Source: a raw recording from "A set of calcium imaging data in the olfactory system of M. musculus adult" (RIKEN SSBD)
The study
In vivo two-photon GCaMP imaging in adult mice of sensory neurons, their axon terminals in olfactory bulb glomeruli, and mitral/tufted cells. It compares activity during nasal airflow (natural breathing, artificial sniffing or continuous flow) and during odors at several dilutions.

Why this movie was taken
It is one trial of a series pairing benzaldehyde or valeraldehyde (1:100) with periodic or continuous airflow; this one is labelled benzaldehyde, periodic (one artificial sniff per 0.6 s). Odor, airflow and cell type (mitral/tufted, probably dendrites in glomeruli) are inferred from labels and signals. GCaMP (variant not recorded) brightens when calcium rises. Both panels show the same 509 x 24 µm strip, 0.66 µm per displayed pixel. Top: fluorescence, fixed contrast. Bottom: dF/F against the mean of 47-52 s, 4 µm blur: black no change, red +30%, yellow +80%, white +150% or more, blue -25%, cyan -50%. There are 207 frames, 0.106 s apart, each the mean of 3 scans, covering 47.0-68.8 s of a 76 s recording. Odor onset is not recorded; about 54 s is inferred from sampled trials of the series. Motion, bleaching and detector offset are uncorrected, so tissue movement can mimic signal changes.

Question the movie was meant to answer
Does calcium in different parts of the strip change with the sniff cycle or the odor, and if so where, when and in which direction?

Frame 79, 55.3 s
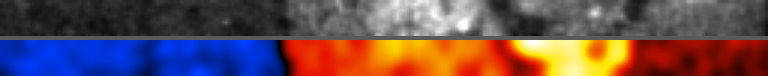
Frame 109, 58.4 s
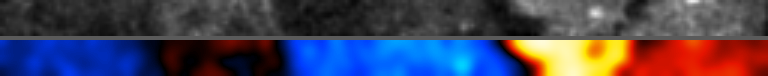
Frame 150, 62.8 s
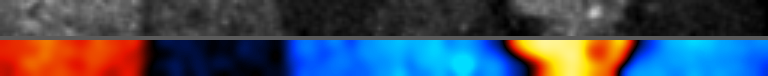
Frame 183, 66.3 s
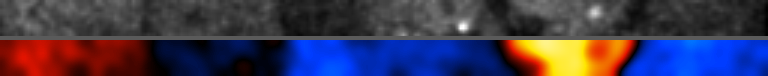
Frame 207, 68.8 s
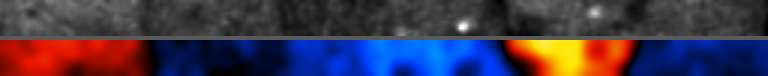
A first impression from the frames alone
Plateau that dips at odor end, then refills for seconds without odor-sized sniff pulses. Seen: this glomerulus is nearly flat in air, then gives about ten large sniff-locked pulses from about 54.8 to 60.5 s. It drops to about +45% near 61.0 s, climbs again over roughly 1-2 s to about +95-100%, and fades slowly to about +70% at 68.8 s. The kymograph shows the dip as one dark band followed by a gradual refill. A passive tail of calcium or GCaMP would fall steadily and should not dip and rise again, so the plateau needs renewed or sustained drive (inference). Candidates are odorant retained in mucus, persistent receptor-neuron firing, recurrent mitral/tufted dendritic excitation, or inhibition at odor end that then lifts. My notes say the plateau also follows benzaldehyde under continuous flow but is nearly absent after valeraldehyde.

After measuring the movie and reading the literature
Glomerulus stays active seconds after benzaldehyde pulses stop
In one strip of a mouse's olfactory bulb, one glomerulus stayed bright for about eight seconds after benzaldehyde pulses appeared to stop in 3 of 3 benzaldehyde trials and 0 of 3 valeraldehyde trials, and the brief dip at odor end is what the last pulse's normal decay would give.

Stimulus times, odor concentration and receptor input are not recorded, so the cause of this plateau is untested. What follows concerns one glomerulus in one strip.

In clean air it is almost silent. Benzaldehyde pulses drive ten large calcium transients. After the last (60.46 s) the signal reaches a minimum at 60.99 s, regains plateau height by about 61.3 s, then declines over more than 10 s. The first reader's description holds, except that the return takes about 0.2 s, not 1-2 s. The plateau appears in 3 of 3 benzaldehyde movies and 0 of 3 valeraldehyde movies. Valeraldehyde drives this glomerulus only weakly, so that comparison is not matched for strength. The dip occurs in 2 of 2 periodic trials and not in the one continuous-flow trial.

Lateral motion cannot produce it: a one-pixel shift changes the signal by at most 0.002 against a 0.12 step. Saturation and repeated frames are excluded. Averaging three scans blurs timing by about a frame and cannot create a plateau of seconds. Axial movement lacks a direct test, but texture is preserved.

The plateau is not a fading indicator: the signal rises again, and a neighbour's equally large transient decays with a 0.22 s constant. Something must sustain calcium in these dendrites. The dip needs no special event. Extrapolating earlier pulse decays predicts the last trough within about 0.03 in both periodic trials, and it falls where the next odor pulse was due.

Whether the sustained drive already exists during odor is less certain. Under continuous flow the troughs climb during odor (0.17 to 0.28), but in the periodic trials they rise little and stay below the later plateau. Pulse-driven suppression could hide it, or it could begin at odor end. Retained benzaldehyde or continued receptor firing is my preferred source (about 0.6); persistent mitral/tufted activity is a real alternative.

A weak residual modulation is inverted relative to odor in 2 of 2 periodic trials. But the continuous-flow trial also shows some power at that period, so sniff gating is only a possibility.

The nearest paper opened reports prolonged glomerular calcium after odor in flies. A mouse "odor afterimage" paper is known here only by title. What remains is a sniff-resolved mouse example. The probable source paper could not be read, and its Fig 8/S8 may plot these traces. A detector trace, terminal imaging and receptor block would decide the cause.

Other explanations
- Passive calcium or indicator tail: against, signal rises from 0.158 to about 0.28 (114) and 0.26 (115); neighbour decays in 0.22 s. About 0.03.
- Lateral motion: against, 1 px changes the signal by at most 0.002. Focus shift: texture correlation stays at least 0.89 through the dip and the frame repeats, but there is no calcium-independent channel. Together about 0.02.
- Odor still delivered after 61 s: airborne odor on periodic flow should give odor-phase pulses; the residue is 13-17% of that amplitude and shifted half a cycle. Receptors saturated by steady vapor are not excluded. About 0.15, overlapping with retained odor.
- Central persistence (recurrent mitral/tufted or external tufted excitation, or release from silenced neighbours): not excluded. The valeraldehyde control does not settle it, because valeraldehyde drives this glomerulus only weakly (odor mean 0.06-0.07 against 0.30-0.32). About 0.3.
- A separate inhibition at odor end that lifts: not needed in 2 of 2 periodic trials, absent in 1 of 1 continuous trial; suppression by each odor pulse, or by the first clean sniff, remains possible. About 0.2.

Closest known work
- Nearest opened: PMC5960692 (passages). Drosophila receptor axons and projection-neuron dendrites are classed on, off or prolonged; calcium outlasts odor in an odor- and glomerulus-specific way. Same: prolonged glomerular response. Differs: insect, no sniff cycle. Left as new here: a mouse glomerulus with sniff-resolved end-of-odor trough and plateau.
- Patterson, Lagier and Carleton 2013 PNAS, "...persist as an odor afterimage" (PMC3761593, could not be opened; title only). Probably a nearer precedent; content unchecked.
- PMC4219419 (passages): mitral responses to 15 s odors with slow rise and decay, occasional OFF responses. Differs: cells, no sniff-phase test.
- PMC3578271 (passages): transient OFF responses in juxtaglomerular neurons. Differs: transient.
- PMC3610170 (passages): GCaMP2 mitral/tufted glomeruli; apparent offset responses tied to sniff bursts. Differs: no plateau in the passages read.
- PMC9352350 (passage): benzaldehyde listed as diagnostic odorant at 8E-11 M for a glomerulus; not shown to be this one.
- PMC7378796 (passages): GCaMP6f decay quoted as about 150 ms.
- Lecoq et al. 2009 (PMC6666444, not open): title only.

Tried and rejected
- Lateral motion, saturation, repeated frames as cause of dip or plateau: rejected. Axial motion: cannot be tested directly.
- Indicator tail: rejected.
- Averaging: each frame is the mean of 3 scans at 0.106 s. This blurs the minimum by about one frame but cannot create a fall over five frames or a plateau of seconds. The 4 µm blur and dF/F scaling are bypassed by using the gray panel; the excerpt ends at 68.8 s, so return to baseline is not seen.
- Refill over 1-2 s: corrected to about 0.2 s.
- Bleed from glomerulus D as cause of the residual modulation: unlikely, gap shows 0.001, though D has 0.009-0.013 at a similar phase.
- Unusable fits: refill in 112 did not converge (no dip); F decay in 112 (0.13 s) starts late; C in 114/115 had almost no decay to fit.
- My first registration script failed on a software option and was rerun.

